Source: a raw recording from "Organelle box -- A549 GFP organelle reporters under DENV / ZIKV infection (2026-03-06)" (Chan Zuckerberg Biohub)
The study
Live A549 human lung adenocarcinoma cells, each well carrying one GFP-tagged organelle marker, were imaged in 3D every 6 h on a spinning-disk confocal in two uninfected wells, a Dengue-virus well and a Zika-virus well. Filming began a few hours after virus was added to the infected wells; the dose is not given.

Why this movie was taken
It is one field of many in a systematic collection, not chosen for what it shows. It is an uninfected control from well B4, one of 17 uninfected fields with this marker (wells A4 and B4); fields of one well may overlap. Left panel: GFP-ATG101, a marker for autophagosome formation sites, as a maximum projection that may not span the whole cell depth, shown with gamma 0.7 and fixed contrast; the brightest parts can saturate. Right panel: label-free phase of the same field, one plane. Scale of the data 0.353 µm per pixel; the fluorescence is reduced in size. Only 4 frames, at 0, 6, 12 and 18 h after the first, so cells can move, divide or detach unseen between frames. Bleaching, drift and focus are not corrected.

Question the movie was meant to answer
Without virus, what do the GFP-ATG101 signal and the cells look like over 18 h, as a baseline for the infected wells?

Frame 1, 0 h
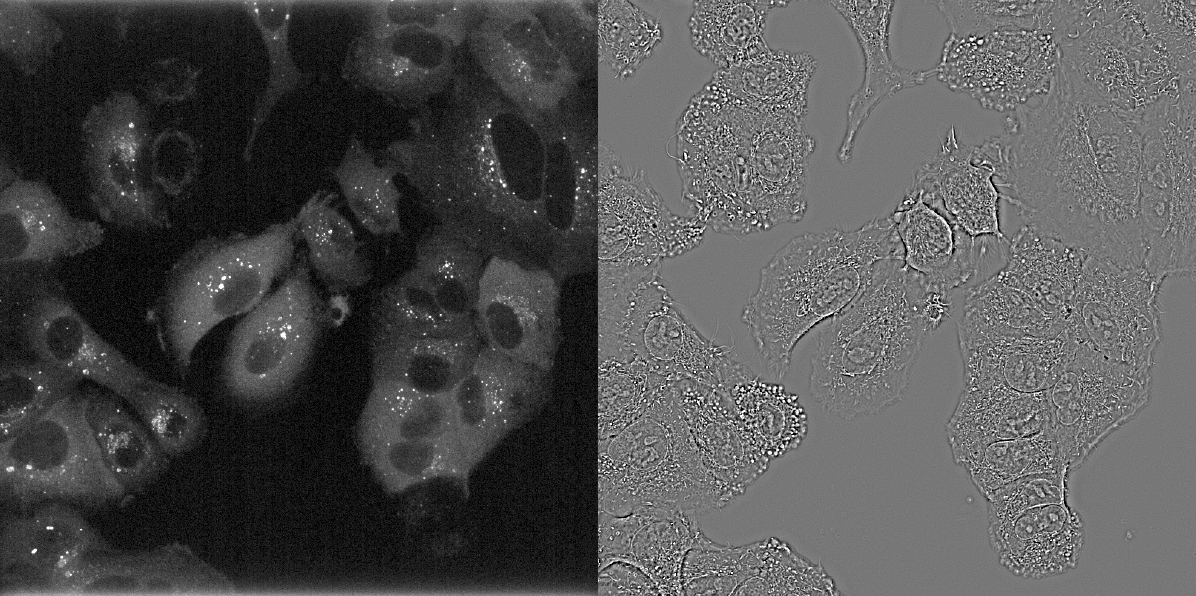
These A549 cells, a lung adenocarcinoma line that grows as epithelial islands, carry GFP on ATG101, a subunit of the ULK1 complex that starts autophagy. From other work, ATG101 binds ATG13 directly and so joins ULK1 and the scaffold FIP200 (PMC5869855). In fed cells mTORC1 restrains this complex and most of it stays dispersed in the cytosol. When restraint eases, complexes gather on ER-associated sites where an autophagosome membrane forms; ATG13 leaves after only about 3 min (PMC7138195). Frames 6 h apart therefore sample the balance of assembly and release, not single events. Without virus, this field shows how far that balance drifts by itself, for comparison with the Dengue and Zika wells.

At the start, most ATG101 is diffuse in the cytoplasm and lower in nuclei, as expected for a largely cytosolic protein. Nearly every cell with clear signal also has puncta, mostly beside the nucleus: a few large, separate spots in the bright central pair, dense granular clusters in two cells of the lower-left island. This suggests basal autophagy, but the dense clusters could also be protein aggregates or autofluorescent lysosomes. Diffuse levels differ between cells, and a few carry almost no reporter, probably through unequal expression. The cells are joined in islands with open space between them. Several cells at free margins are rimmed with refractile vesicles, so these occur without virus. Two cells at the centre are more compact, perhaps partly retracted.

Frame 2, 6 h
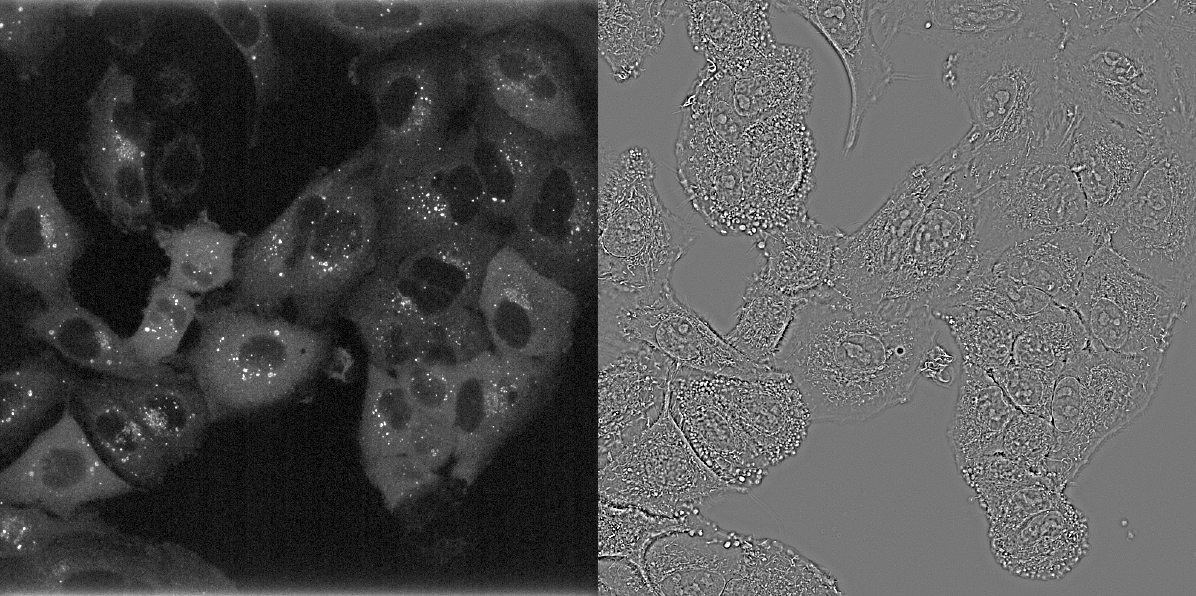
Without virus, the cells are dividing and rebuilding contacts while ATG101 holds much the same balance. In the right-hand island, two bright adjoining cells have been replaced by four smaller ones of similar brightness, and a dimmer neighbour probably by two, so several cells there probably divided unseen. One of the bright central pair probably did too: a single large bright cell remains, beside two small adjoining ones of similar brightness, though migration could also explain that pair. In other work autophagy initiation is repressed during mitosis and ATG13 puncta last about 3 min (PMC7138195). The presumed daughters already carry puncta, so if these are assembly sites, initiation has resumed; longer-lived lysosomes or aggregates could instead have been inherited.

The islands on either side are now bridged by the central cells, which spread into the open space. Where the two compact cells sat there are now two broad, flat, dimmer cells, probably the same ones. If so, my "partly retracted" reading needs revising: they may have been recent daughters still respreading, with thinning lowering their diffuse signal.

Elsewhere puncta stay mostly perinuclear, and their density over the covered area is within about 15% of 0 h, consistent with steady basal autophagy. Dense granular clusters are still present in the lower-left island; if these are the same cells, long-lived aggregates or lysosomes become likelier than brief assembly sites.

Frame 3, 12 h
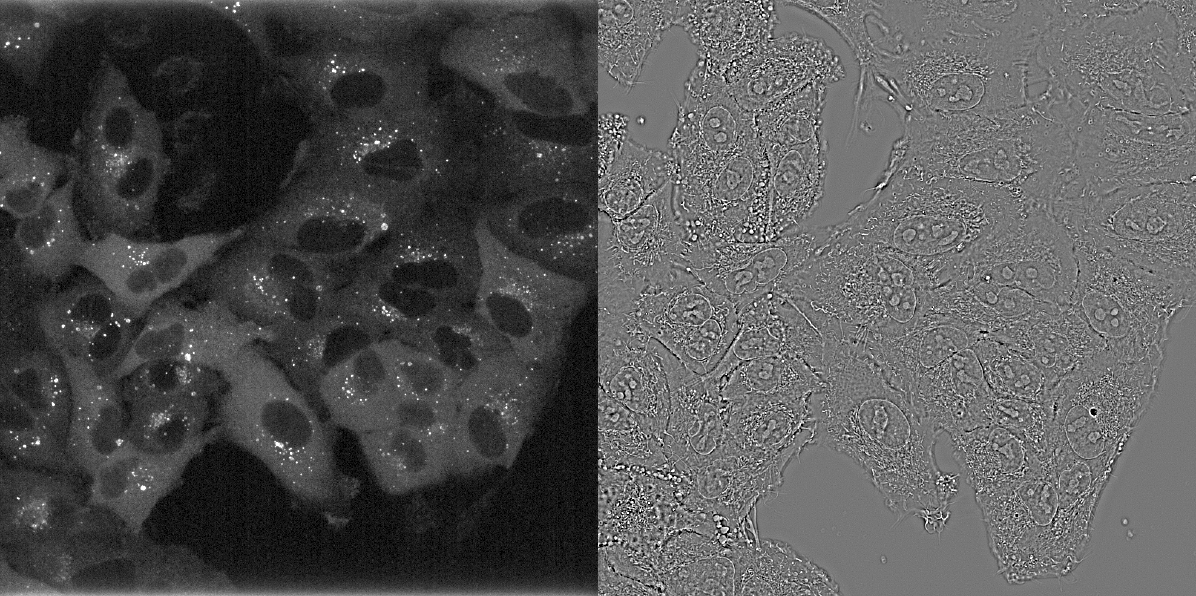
Uninfected cells make their largest step toward one sheet, covering about 86% of the field against 72% at 6 h, while ATG101 stays mostly cytosolic with perinuclear puncta. The gap beside the two small bright cells has closed: those cells, probably now spread, lie stretched between neighbours, and the large bright cell has elongated toward open space. This looks like contact-building, migration and growth rather than stress.

The presumed daughters have irregular nuclei, one elongated and one so deeply notched that it could be lobed or two touching nuclei. Neither argues against the division suggested at 6 h.

Division probably continues. In the lower-left island, two cells of similar brightness occupy the area near the former single bright cell, possibly its daughters, and both contain puncta. At the left edge two bright cells with a sharp border lie where one nucleus was seen, and the low-ATG101 part of the upper-left island has gained a nucleus. A dim cell in the left island now has two nuclei pressed together where a one-nucleus cell lay before; it may have failed cytokinesis, divided very recently or moved in.

The two dim cells with dense granular clusters appear to have shifted together, each keeping its cluster. This strengthens the case for long-lived lysosomes or aggregates, although repeated assembly at one site could look the same. Puncta density has not risen, so there is no sign of widespread autophagy induction.

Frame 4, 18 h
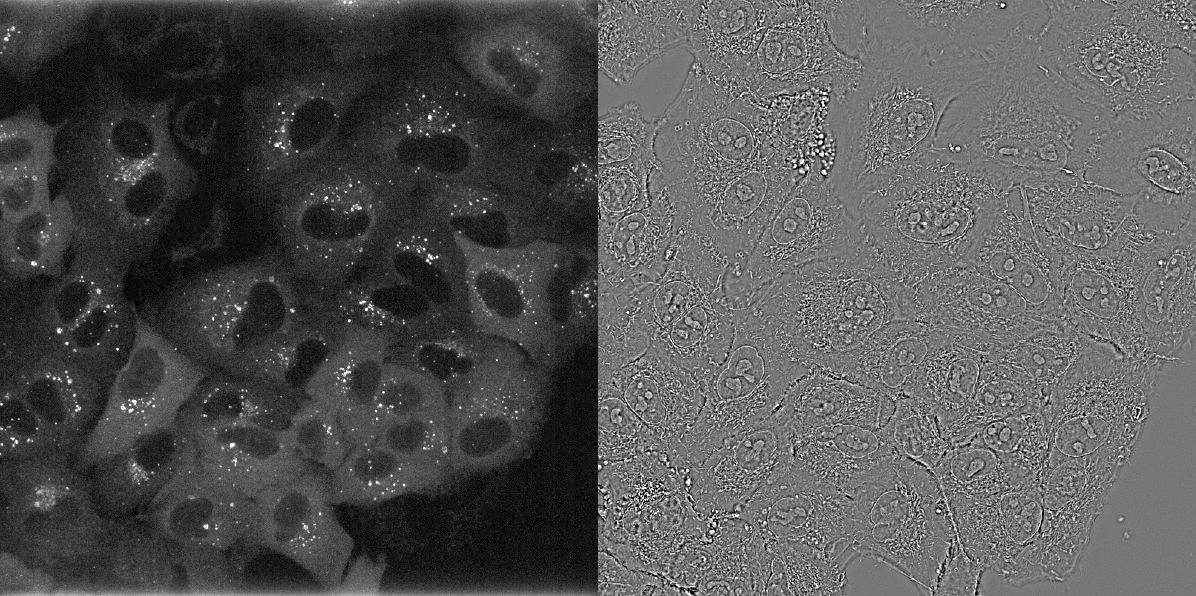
Uninfected cells have now nearly closed the sheet, covering about 90% of the field: neighbours spread thinly across the upper gap, and bright cells fill the bay between the lower islands. Five bright nuclei lay on the left side of the bay or along it at 12 h, and five are there now, four of them in the bay. Migration and spreading can therefore explain the filling without new divisions, though 6 h could hide one.

ATG101 remains mostly cytosolic, with perinuclear puncta. Puncta density is unchanged overall; the brightest are about a fifth denser than at 12 h, a small rise that a slightly sharper image could produce. Basal autophagy therefore looks steady even as the cells rearrange. The two dim cells with dense granular clusters have probably moved apart, each keeping a cluster, which again favours long-lived lysosomes or aggregates.

The bright cell with a deeply notched nucleus at 12 h, if it is the same one, now shows a single nucleus with a notched outline, so lobing fits better than failed cytokinesis. The dim cell in the left island still has two nuclei pressed together, now with a row of puncta between them.

Refractile vesicles have receded from most cells as margins spread and joined, but in the upper-left island one compact cell with little ATG101 signal is packed with larger ones. Cells there already carried such vesicles, so this could be lipid storage concentrated in one cell, or early death; its neighbours look unaffected.

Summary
ATG101 works with ATG13, FIP200 and ULK1. In other work, this complex stays mostly cytosolic in fed cells and gathers briefly where autophagosomes form. Here, uninfected A549 cells kept ATG101 mostly diffuse, with perinuclear puncta, while they divided and their islands merged.

At 0 h open space separated the islands, and a compact central pair sat beside two bright cells. By 6 h broad, flat cells, probably that compact pair respread, bridged the gap. In the right-hand island two bright cells had become four smaller ones, and a small bright pair at the centre suggested another unseen division. By 12 h the sheet was largely joined, with a notch above and open space below, and more cells had probably divided in the left islands. By 18 h thin cells covered the upper notch and bright cells filled the lower bay; the lower-right remained free.

Spreading, migration and division together explain the cover rising from about 68% to 90% of the field. No mitosis was caught and cell identities are inferred. Puncta persisted throughout, consistent with basal autophagy, but 6 h sampling cannot follow single assembly events or measure flux.

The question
Partly answered. In this field, uninfected cells remained attached, spread, multiplied and increasingly joined. ATG101 stayed cytosolic, low in nuclei and punctate near them in all four frames, without widespread cell loss. Counted per covered area, all puncta together stayed within about 10% of the 0 h density and typical cytoplasmic signal within about 6%. The brightest puncta were about a third denser at 18 h than at 0 h, but the last frame is slightly sharper. Comparing 0 h with 18 h shows this best; 6 h and 12 h show the rearrangement in between.

The baseline is not static: cell number, contact and thickness changed, and cells differed widely in diffuse signal. Three other uninfected fields also filled in, with little overall change or a modest fall in puncta density, so this pattern is not peculiar to this field. Bleaching, focus and an incomplete projection could still hide modest shifts, and all 17 uninfected fields are needed for a normal range.

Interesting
1. Puncta do not simply follow diffuse ATG101. Counts around 15 nuclei at 0 h and 23 at 18 h showed no clear relation to cytoplasmic signal, and some dim cells had more puncta than the brightest. Assembly may depend on cell state more than on reporter amount. Moderate confidence, since bright cytosol can mask puncta. Test: count puncta against expression in all fields, with FIP200 and WIPI2 staining.

2. One upper-left cell probably has two nuclei at 6, 12 and 18 h, with ATG101 puncta between them, and a second cell in the left island shows the same at 12 and 18 h. Puncta may gather near a shared centrosome or Golgi region, or lysosomes there may autofluoresce. Moderate confidence in two nuclei, low in the mechanism. Test: membrane, centrosome, Golgi and LAMP1 markers, and untagged cells.

3. Refractile vesicles are part of the uninfected baseline. They rim many cells at free margins at 0 and 6 h, fall to about half by 18 h as the sheet closes, and then fill one compact low-ATG101 cell in the upper-left island. Other uninfected fields also contain vesicle-rich cells, so such cells alone should not be read as viral damage. They could be lipid stores, vacuoles or, in the packed cell, early death. Test: lipid dye, a caspase reporter and faster imaging.

